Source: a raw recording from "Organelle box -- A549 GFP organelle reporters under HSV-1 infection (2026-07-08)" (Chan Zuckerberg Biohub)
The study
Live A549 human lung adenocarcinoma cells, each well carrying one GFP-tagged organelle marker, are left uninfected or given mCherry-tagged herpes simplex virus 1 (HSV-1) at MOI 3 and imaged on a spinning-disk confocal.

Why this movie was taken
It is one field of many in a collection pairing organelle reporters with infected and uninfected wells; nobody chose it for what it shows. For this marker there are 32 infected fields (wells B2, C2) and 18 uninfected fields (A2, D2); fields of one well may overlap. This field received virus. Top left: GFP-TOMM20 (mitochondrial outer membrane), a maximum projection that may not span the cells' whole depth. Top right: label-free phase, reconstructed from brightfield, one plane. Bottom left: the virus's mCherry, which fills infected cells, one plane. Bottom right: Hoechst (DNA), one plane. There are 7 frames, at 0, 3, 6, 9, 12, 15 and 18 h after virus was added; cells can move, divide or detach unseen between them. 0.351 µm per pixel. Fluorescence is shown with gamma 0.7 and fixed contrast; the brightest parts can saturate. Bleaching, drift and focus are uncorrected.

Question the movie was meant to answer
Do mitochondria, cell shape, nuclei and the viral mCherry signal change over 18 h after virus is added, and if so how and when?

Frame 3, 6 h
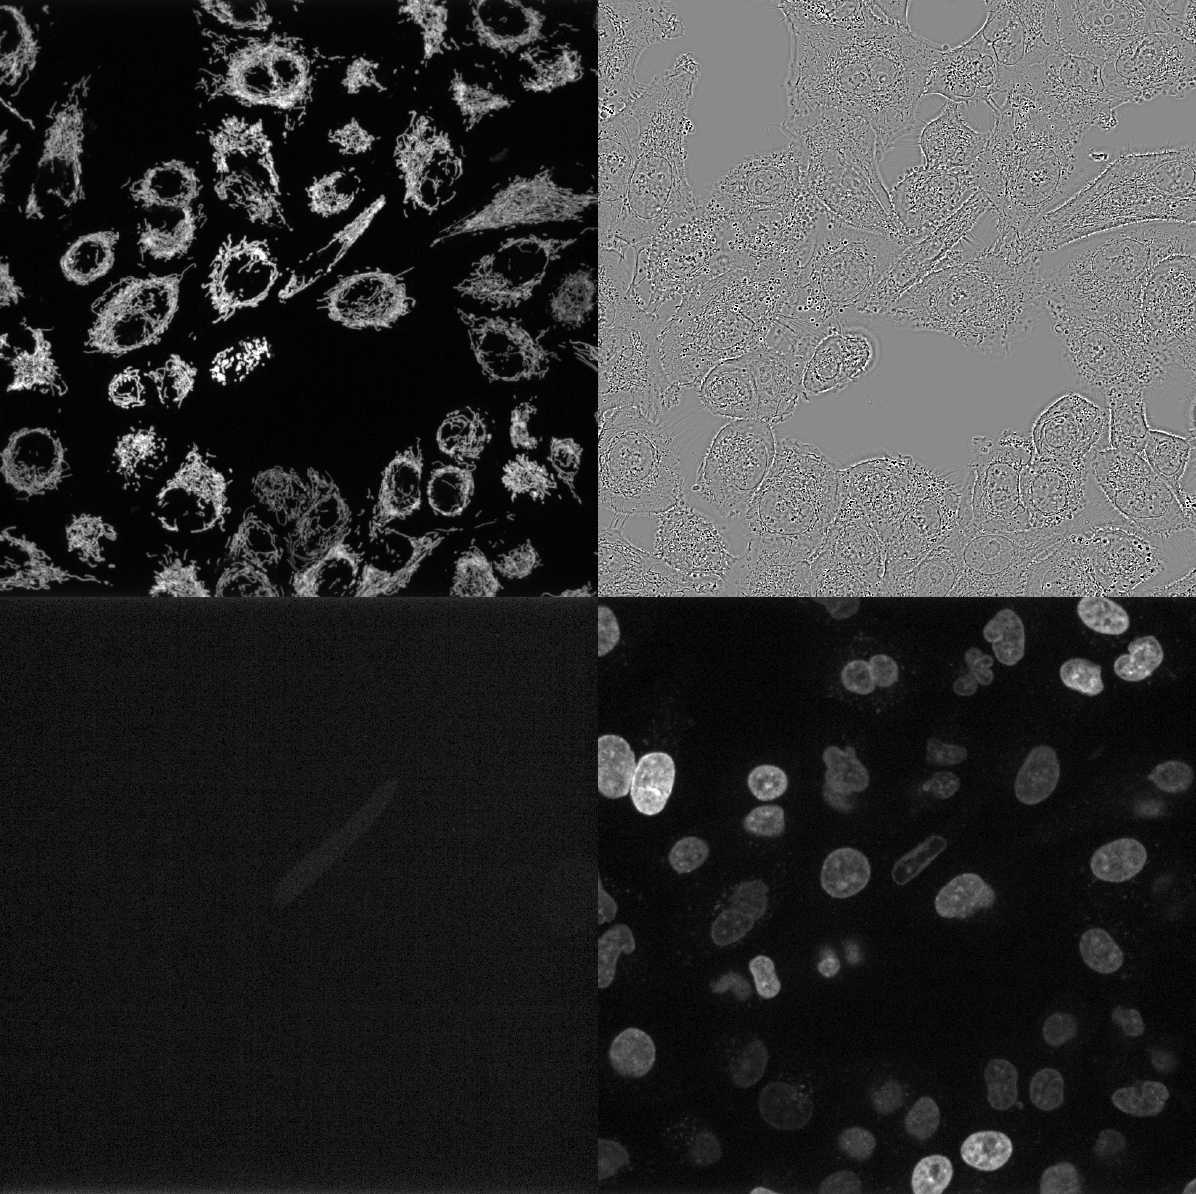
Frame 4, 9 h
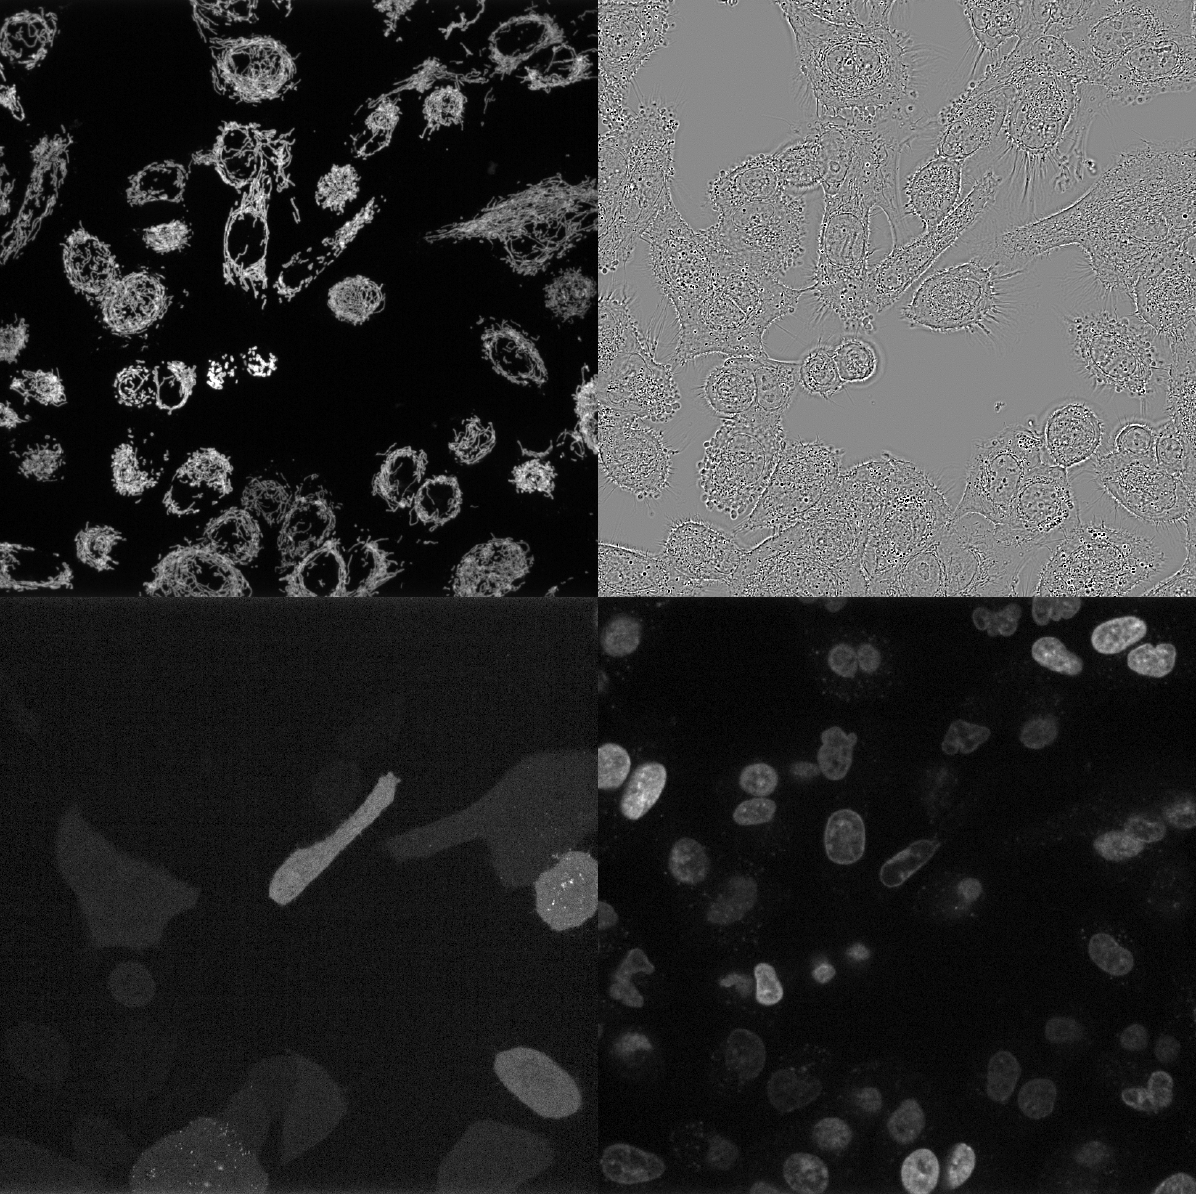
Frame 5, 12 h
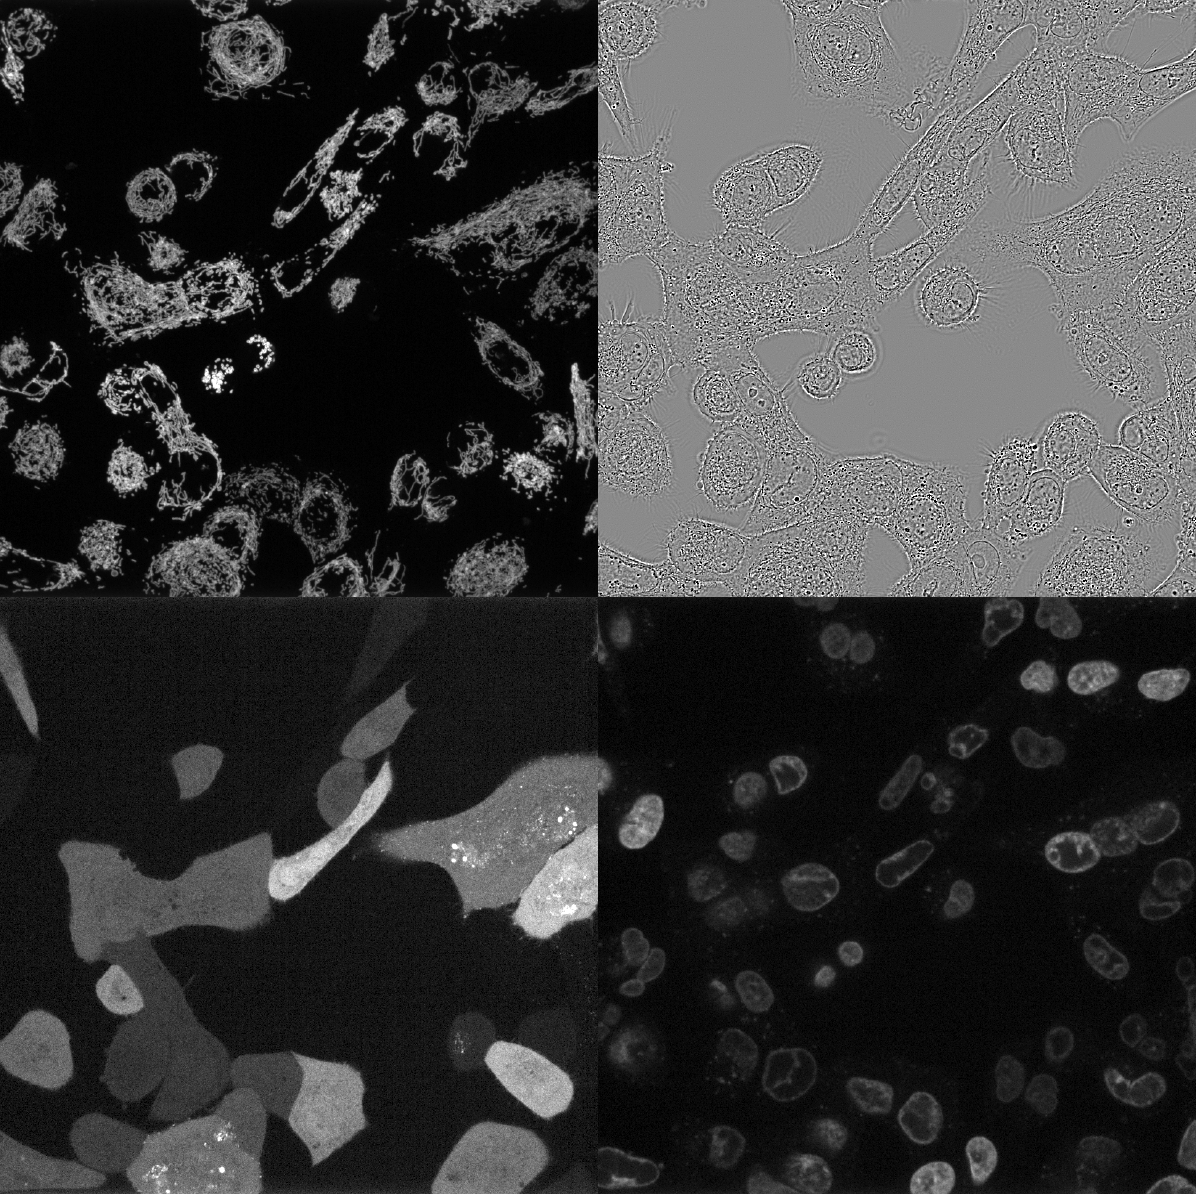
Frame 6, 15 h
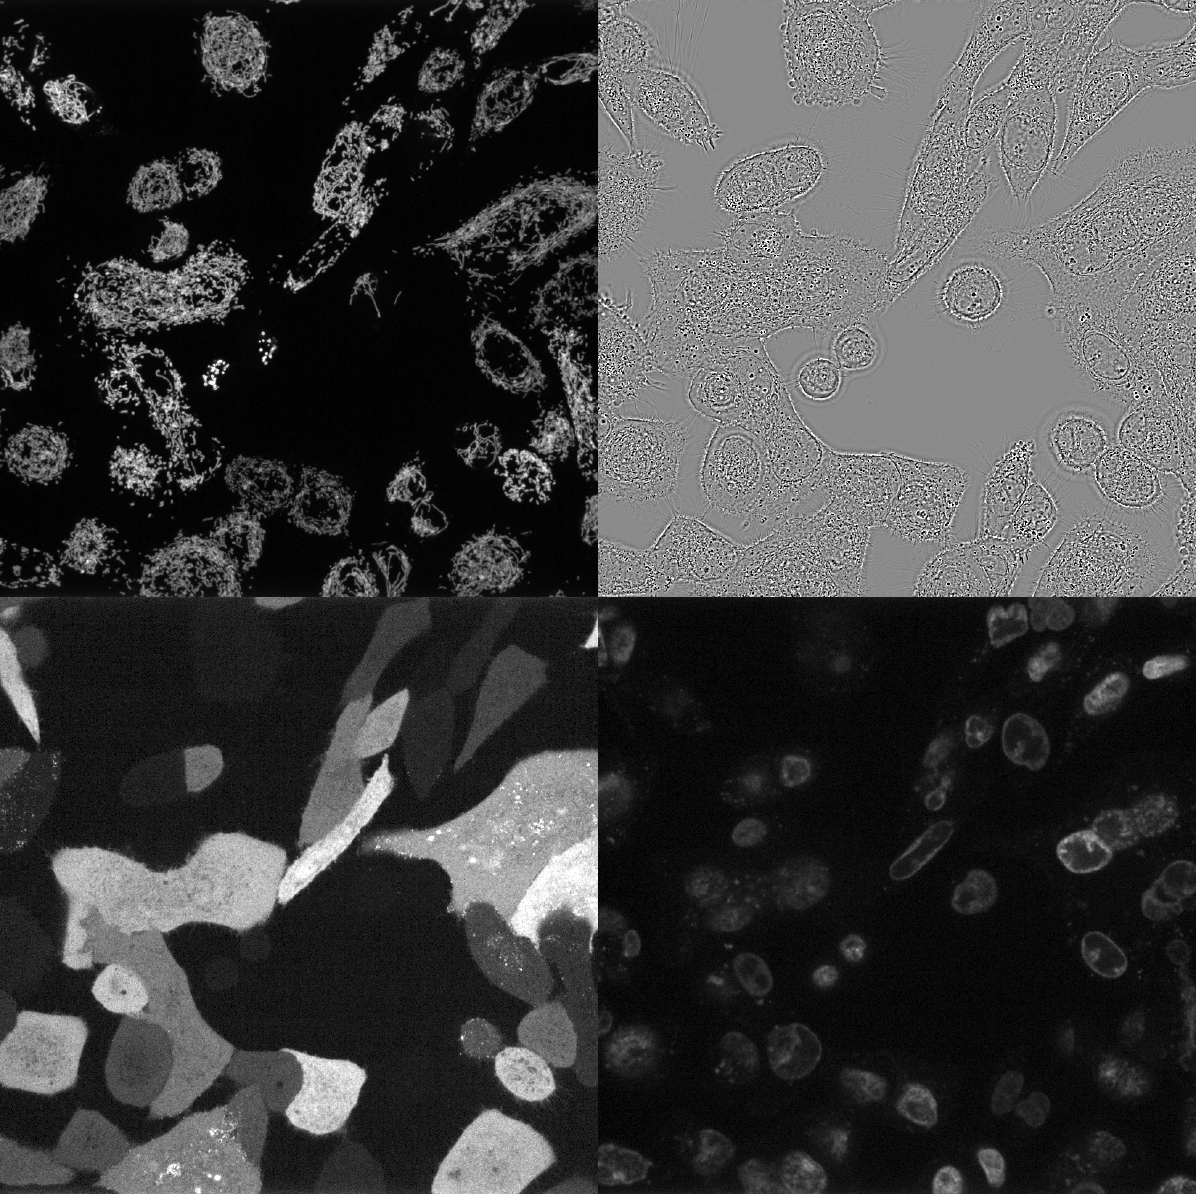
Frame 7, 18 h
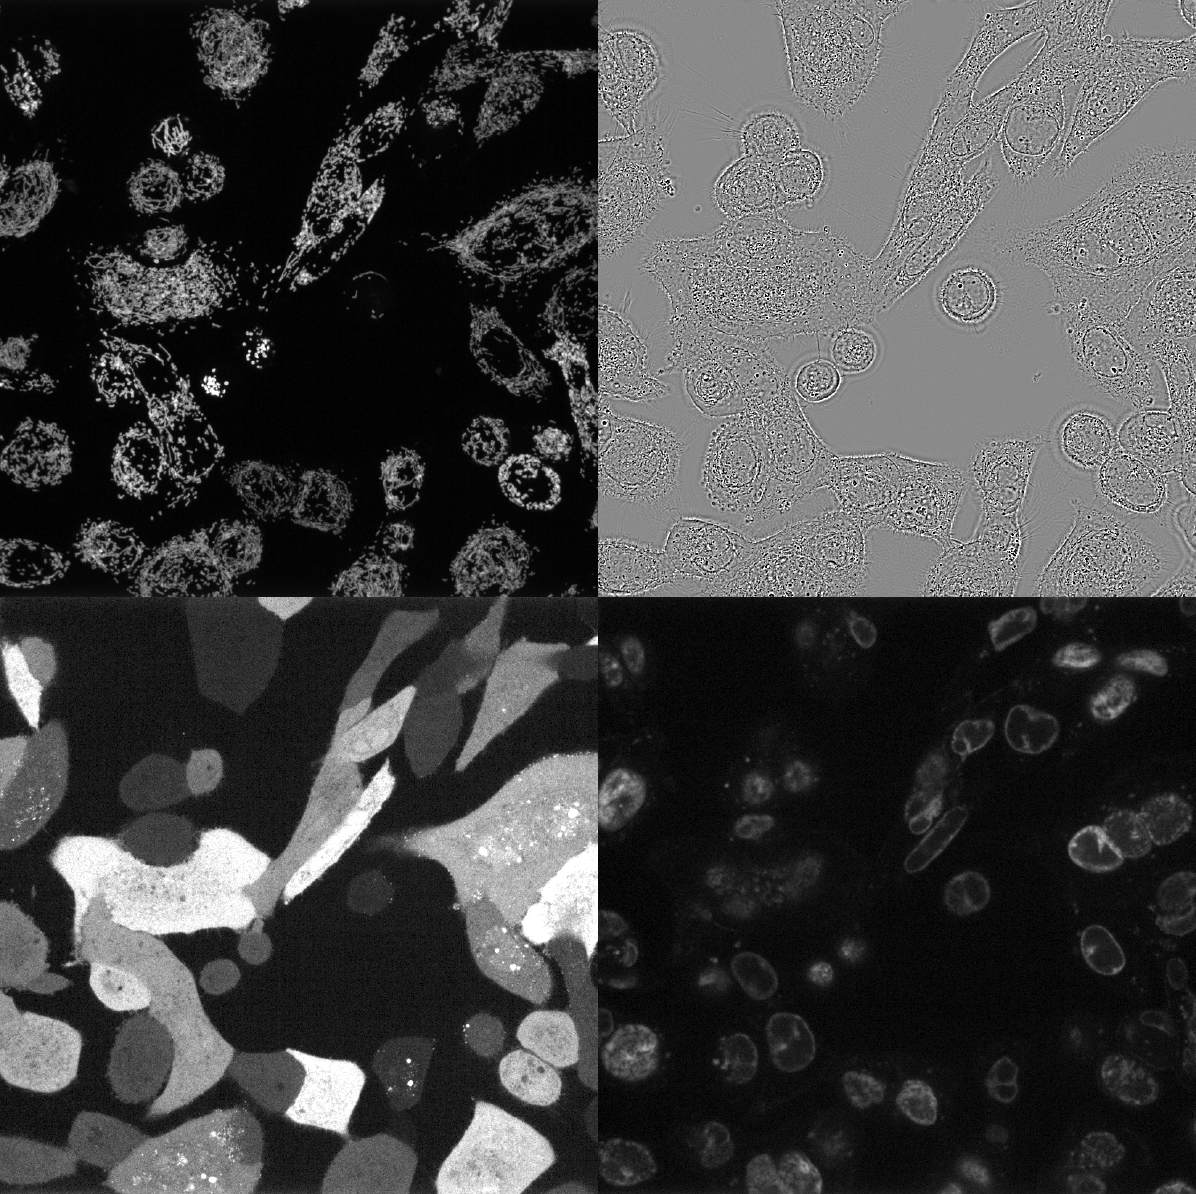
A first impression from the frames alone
Infected cells appear to fuse with neighbours, including one that was mCherry-negative, and their mitochondria mix. Seen: between 9 and 12 h a faintly positive broad cell and an mCherry-negative neighbour become one two-lobed body with an even mCherry level and at least three nuclei. Between 12 and 15 h a rounded and an elongated cell with different mCherry levels come to share one outline, one mCherry level and one dense mitochondrial mass. Sharp mCherry steps persist at most other borders, so light spread or simple contact does not explain the evenness. Known: HSV-1 fusion glycoproteins can make syncytia, but wild-type strains rarely do. Inference: this reporter strain, or these A549 cells, permits limited, early cell-cell fusion, which would pass viral products to cells that had not expressed the reporter and complicates cell-by-cell counts. Overlap of cells, or a cell that was already multinucleate spreading, remains possible with 3 h gaps.

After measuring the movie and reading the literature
Some herpes-infected lung cells appear to merge
In one herpes-infected field, two groups of separate lung cells, one including a cell with no visible viral colour, seem within 3 hours to become bodies with one even viral colour and several nuclei, though no membrane was imaged to prove that they joined.

HSV-1 uses a fusion machine to enter cells, and the same proteins on an infected cell can join it to a neighbour. Ordinary infections are reported to do this rarely (PMC5962101). Do cells here really join?

The decisive tests are missing: no membrane marker, no two-colour mixing, 3 h gaps, unknown strain. The one specificity test I could run on mitochondria came out against the first reader's argument. Separate mitochondrial masses became one in 26% of 278 neighbouring pair-intervals in infected fields but 36% of 151 in uninfected fields. GFP is a maximum projection, so crowding alone can merge masses. I drop mitochondrial mixing as evidence.

What remains is mCherry and nuclei. In event A a body at 35-38 lies beside a neighbour at about 0-4 at 9 h, a 12-fold step. At 12 h both lobes read about 192-217 in one outline, unsaturated, with steps of 1.24x, 1.17x and 1.13x at 12, 15 and 18 h; 18 h is partly saturated. Real borders gave 1.32-23x. About four nuclei are inside, two from a cell binucleate at 0 h. In event B, cells at 140 and 12 become one body at 282-318 at 15 h; at 18 h it is less even beside an overlapping spindle.

Of 6 candidates in 4 infected fields, 3 began with a clear difference: A, B and one in B_2_9 (95 and 21, then 264/265, then 453/484). The two in C_2_0 and one in C_2_2 are weaker. Two uninfected fields showed none by eye, but without a cytosolic colour that says little.

Against the reading: an automated tracker found 0 of 39 matched pairs in this movie and 12 of 140 overall, several unreliable; it could not link event A's fast-moving nucleus, so identity rests on my eye. Touching cells can pass through equal levels, and an unfused cell can jump from about 5 to 194 in 3 h.

Could image processing produce it? The projection could make mitochondria look merged. It could not even out mCherry, a single plane; gamma was undone. A single plane can hide an overlapping cell or a nucleus.

I keep fusion at about 80%, for these few bodies only. Membrane merger, viral cause and any strain or cell-line property are untested. 'Negative' means below reporter detection: at MOI 3 the partner may already carry virus. If right, mCherry onset per cell is confounded in such bodies. HSV-1 fusion, including with uninfected neighbours, is known; a live A549 before-and-after case is all that is left as new.

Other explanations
1) Touching cells that happen to reach equal mCherry, about 11%. For: in C_2_2 two lobes matched at 9 h (1.17x), then diverged to 1.46x; the C_2_0 spindle and upper body were near-equal at 12-15 h (1.25x, 1.19x) and 1.34x at 18 h; an unfused cell went from about 5 to 194 in 3 h. Against: A stays matched while rising about 4x, and B_2_9 matches over 2 frames.
2) Overlap of stacked cells, about 5%. Against: one level and one outline in a single mCherry plane. For: GFP is a projection and the volume was not available.
3) A cell already multinucleate spreading, or a partner misidentified between 3 h frames, about 3%. For: one member of A was binucleate at 0 h; the tracker did not link A. Against: nuclei can be matched one to one by eye.
4) Sister cells with incomplete division, about 1%: no division seen, and levels differed 12x.
5) Fusion unrelated to virus: not excluded. Two controls show binucleate cells but no joining I could see; they cannot show cytosol mixing.
Saturation, bleed and splicing do not explain 12 h: no saturated pixels in the boxes and sharp steps nearby.

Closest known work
NEAREST, opened in passages: PMC5962101. States that fusion rarely occurs in HSV-1 infections; strains KOS and 17 form syncytia with salubrinal; the gB A855V mutant gives 20% fusion at 12 h at MOI 1 and prefers to fuse with uninfected neighbours. Same: HSV-1 fusion by about 12 h, including uninfected partners. Differs: Vero cells, fixed images or flow cytometry, known strains.
Left as new: only a live A549 series that follows named cells before and after, including a reporter-negative partner.
Also opened in passages: PMC10892784, strain ANG forms syncytia through gB; no live organelle imaging in the passages read. PMC13556964, review of syncytium-forming HSV-1. PMC7948757, HSV-1 reporter staging with TOM20 in fibroblasts; syncytia did not appear in the passages returned.
Not opened, search text only: PMC12499918, HSV-1 evolving towards syncytial plaques in Vero; PMC10675736, strain differences in spread and syncytium assays.
Searches cover titles and abstracts only.

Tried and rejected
Mitochondrial merging as evidence: rejected, more frequent in uninfected fields (36% of 151) than infected (26% of 278). Automated mCherry-matching as an event counter: rejected, 0/39 in this movie although two events are visible, and false or non-persistent hits elsewhere. Same-frame nucleus-pair matching (49% of 175 near, 11% of 2609 far): weak support only, inflated by binucleate cells and over-split nuclei. Reporter jump as proof: rejected. Equality in one frame as proof: rejected, C_2_2 and C_2_0 counterexamples. Multinucleate counts in controls as sole test: rejected, binucleate cells are common there.

